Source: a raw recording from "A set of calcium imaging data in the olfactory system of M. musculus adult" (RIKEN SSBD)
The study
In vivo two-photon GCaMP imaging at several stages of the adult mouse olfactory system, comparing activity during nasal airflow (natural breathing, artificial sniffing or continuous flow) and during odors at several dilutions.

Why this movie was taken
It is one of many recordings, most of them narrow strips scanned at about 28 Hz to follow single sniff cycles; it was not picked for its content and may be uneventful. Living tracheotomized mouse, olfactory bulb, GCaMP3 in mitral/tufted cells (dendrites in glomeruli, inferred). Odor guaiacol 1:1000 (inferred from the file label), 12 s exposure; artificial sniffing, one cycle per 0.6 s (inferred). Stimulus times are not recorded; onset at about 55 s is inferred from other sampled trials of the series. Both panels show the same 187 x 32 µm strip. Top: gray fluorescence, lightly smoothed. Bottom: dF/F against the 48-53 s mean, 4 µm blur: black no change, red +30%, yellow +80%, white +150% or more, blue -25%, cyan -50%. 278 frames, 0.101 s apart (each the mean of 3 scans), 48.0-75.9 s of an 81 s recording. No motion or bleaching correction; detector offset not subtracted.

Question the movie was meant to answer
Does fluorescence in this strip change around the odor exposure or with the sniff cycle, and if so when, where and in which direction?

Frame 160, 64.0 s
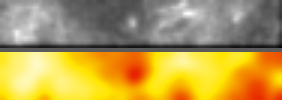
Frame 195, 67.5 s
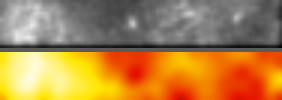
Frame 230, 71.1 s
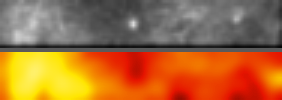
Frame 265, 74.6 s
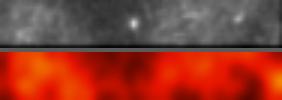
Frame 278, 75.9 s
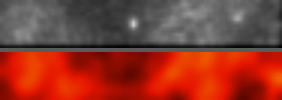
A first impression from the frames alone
Offset rebound of mitral/tufted calcium with near loss of the sniff ripple. Frames and notes: after a slow fall with deepening pulses (up to about 30% near 67 s), the second glomerulus climbs from about 67.2 s to +124% at 68.1-68.2 s, its ripple shrinks to under a third, then returns as the signal declines. The first glomerulus keeps its full pulses throughout, so the sniff drive did not stop. A higher mean with less modulation means the dendrites are active over more of the cycle. Inference: falling concentration frees receptors from over-drive (depolarization block or strong adaptation), or lifts a phasic inhibition that had been carving the ripple. The second idea explains both the rise and the flattening with one cause.

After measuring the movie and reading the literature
Second brightening weakens a glomerulus's sniff pulses
About 12 seconds into the smell response, probably as the odor is switched off, one of two neighbouring smell-processing units brightens back to its earlier maximum and its sniff-by-sniff pulses shrink to about a third to a half in all four recordings of one field, but in three of the four the shrinking is no more than that brightness usually shows.

What could not be tested comes first. There is no odor trace, exposure never varied, receptor axons were not imaged and the indicator's ceiling is unknown. Offset timing and mechanism are therefore inferences. The one available test against a brightness ceiling went mostly against the first reader.

What is seen is solid. The right glomerulus jumps within a sniff and fades; the left climbs over about three seconds, holds a plateau, and slowly develops deep sniff-locked troughs. About twelve seconds after the response began, the left rises again, here from +163% to +199%. This happens in 4 of 4 trials, 12.1-12.4 s after onset, although onset itself varies by 0.8 s. It follows the stimulus, not the recording clock. With a stated 12 s exposure, odor offset is the natural reading.

Left ripple falls in 4 of 4, to 0.36, 0.55, 0.49 and 0.50 of its level just before; 'near loss' suits only this movie. The right glomerulus does the opposite: ripple grows by 13-31% in 4 of 4, and its mean rises too, later and less. So sniffing did not stop, and the event is shared by both glomeruli. All four trials appear to come from one field, so the count is one pair of glomeruli.

Evidence against reading the ripple loss as neural: rebound peaks match the earlier plateau within about 5%, and at similar brightness the plateau ripple was already small. Only movie 26 falls clearly below it, 1 of 4. With an assumed ceiling of 2.3 F0 much of the loss goes in three trials; with 2.5-3.0 F0, 30-60% stays. Subtracting the strip between the glomeruli leaves no clear loss in movie 30 (0.75). 'Active over more of the cycle' is therefore possible, not shown.

Could processing have made it? Averaging three scans removes under 5% of a 0.6 s rhythm and acts equally at all times. The result survives with and without gamma inversion and in the separately scaled colour panel. Both panels come from the same fluorescence, so this excludes display effects but not detector or indicator limits. The excerpt ends at 75.9 s and hides full recovery. Motion, clipping and duplicated frames do not account for it.

Offset responses in these dendrites are known, and release of inhibition has been suggested as their cause (PMC13066794); OFF cells tracking duration are known (PMC3578271). What remains unfound in print is the opposite ripple change in neighbours at offset. The source paper was inaccessible and may plot it. Varied duration and receptor-axon imaging would decide.

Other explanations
1. Brightness ceiling, in the indicator or the cells, produces the ripple loss but not the rise. For: equal plateau and rebound peaks; no ripple deficit at matched brightness in 3 of 4; with an assumed ceiling of 2.3 F0 the linearised ripple changes little in 29 and 30 (0.79 to 0.67, 0.74 to 0.67), modestly in 27 (0.96 to 0.77), more in 26 (0.73 to 0.48). Against: ceilings of 2.5-3.0 F0 leave a 30-60% loss, and movie 26 falls below its matched plateau. About 60% that it accounts for most of the ripple loss.
2. Delayed response timed from onset. Not excluded, because exposure is always 12 s. About 15%.
3. Airflow or pressure step at valve switching. Not excluded. About 12%.
4. Motion, focus or splicing: about 3%.
5. Scatter from the right glomerulus: unlikely as the cause of the rise, since the left rises earlier and more. Scattered or out-of-focus light does share in the signal, as the strip between the glomeruli also rises, and subtracting it weakens the ripple loss in movies 27 and 30.
6. Paused sniffing: rejected; right pulses continue and grow 4/4.

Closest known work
Nearest: PMC13066794 (opened in passages). Two-photon GCaMP6f in mitral/tufted glomerular dendrites of awake mice; offset responses are common, anticorrelated with ON responses, include rebound excitation after suppression, and are suggested to come from release of odor-evoked inhibition. Same: cells, compartment, offset rise, proposed cause. Different: here one strongly ON glomerulus rises again to its own earlier maximum, and ripple is followed under an inferred fixed artificial sniff. LEFT AS NEW: only the opposite ripple changes of two adjacent glomeruli, in one field.

PMC3578271 (opened in passages): OFF responses in juxtaglomerular neurons, shown by varied duration to follow offset; 2% of glomerular regions had OFF responses. Has the test missing here; different cells.

PMC8059884 (opened in passages): glutamate input to M/T dendrites can be tonic or respiration-coupled, depending on odor and concentration, and can outlast the odor. Allows a receptor-side account. No rebound in the passages read.

PMC8127944 (opened in passages): cites inhibition-induced rebound in tufted cells.

PMC3610170 (opened in passages): apparent offset responses can come from sniff bursts.

PMC4672005 (opened in passages): adaptation resembles lower concentration in M/T responses; not a rebound.

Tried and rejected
Checks swapped left and right labels and hence used the wrong onset; their numbers are not used. My first matched-brightness comparison hinted that movie 29 was lower too; non-overlapping fits do not support that and I withdraw it. Sliding-fit minima exaggerate the loss slightly, so fixed windows are the headline. Added in a check: no gamma inversion, colour-panel decoding, background subtraction, second harmonic, phase slip, and averaging loss. Ceiling linearisation used assumed ceilings and bounds saturation without measuring it. Source paper not found.

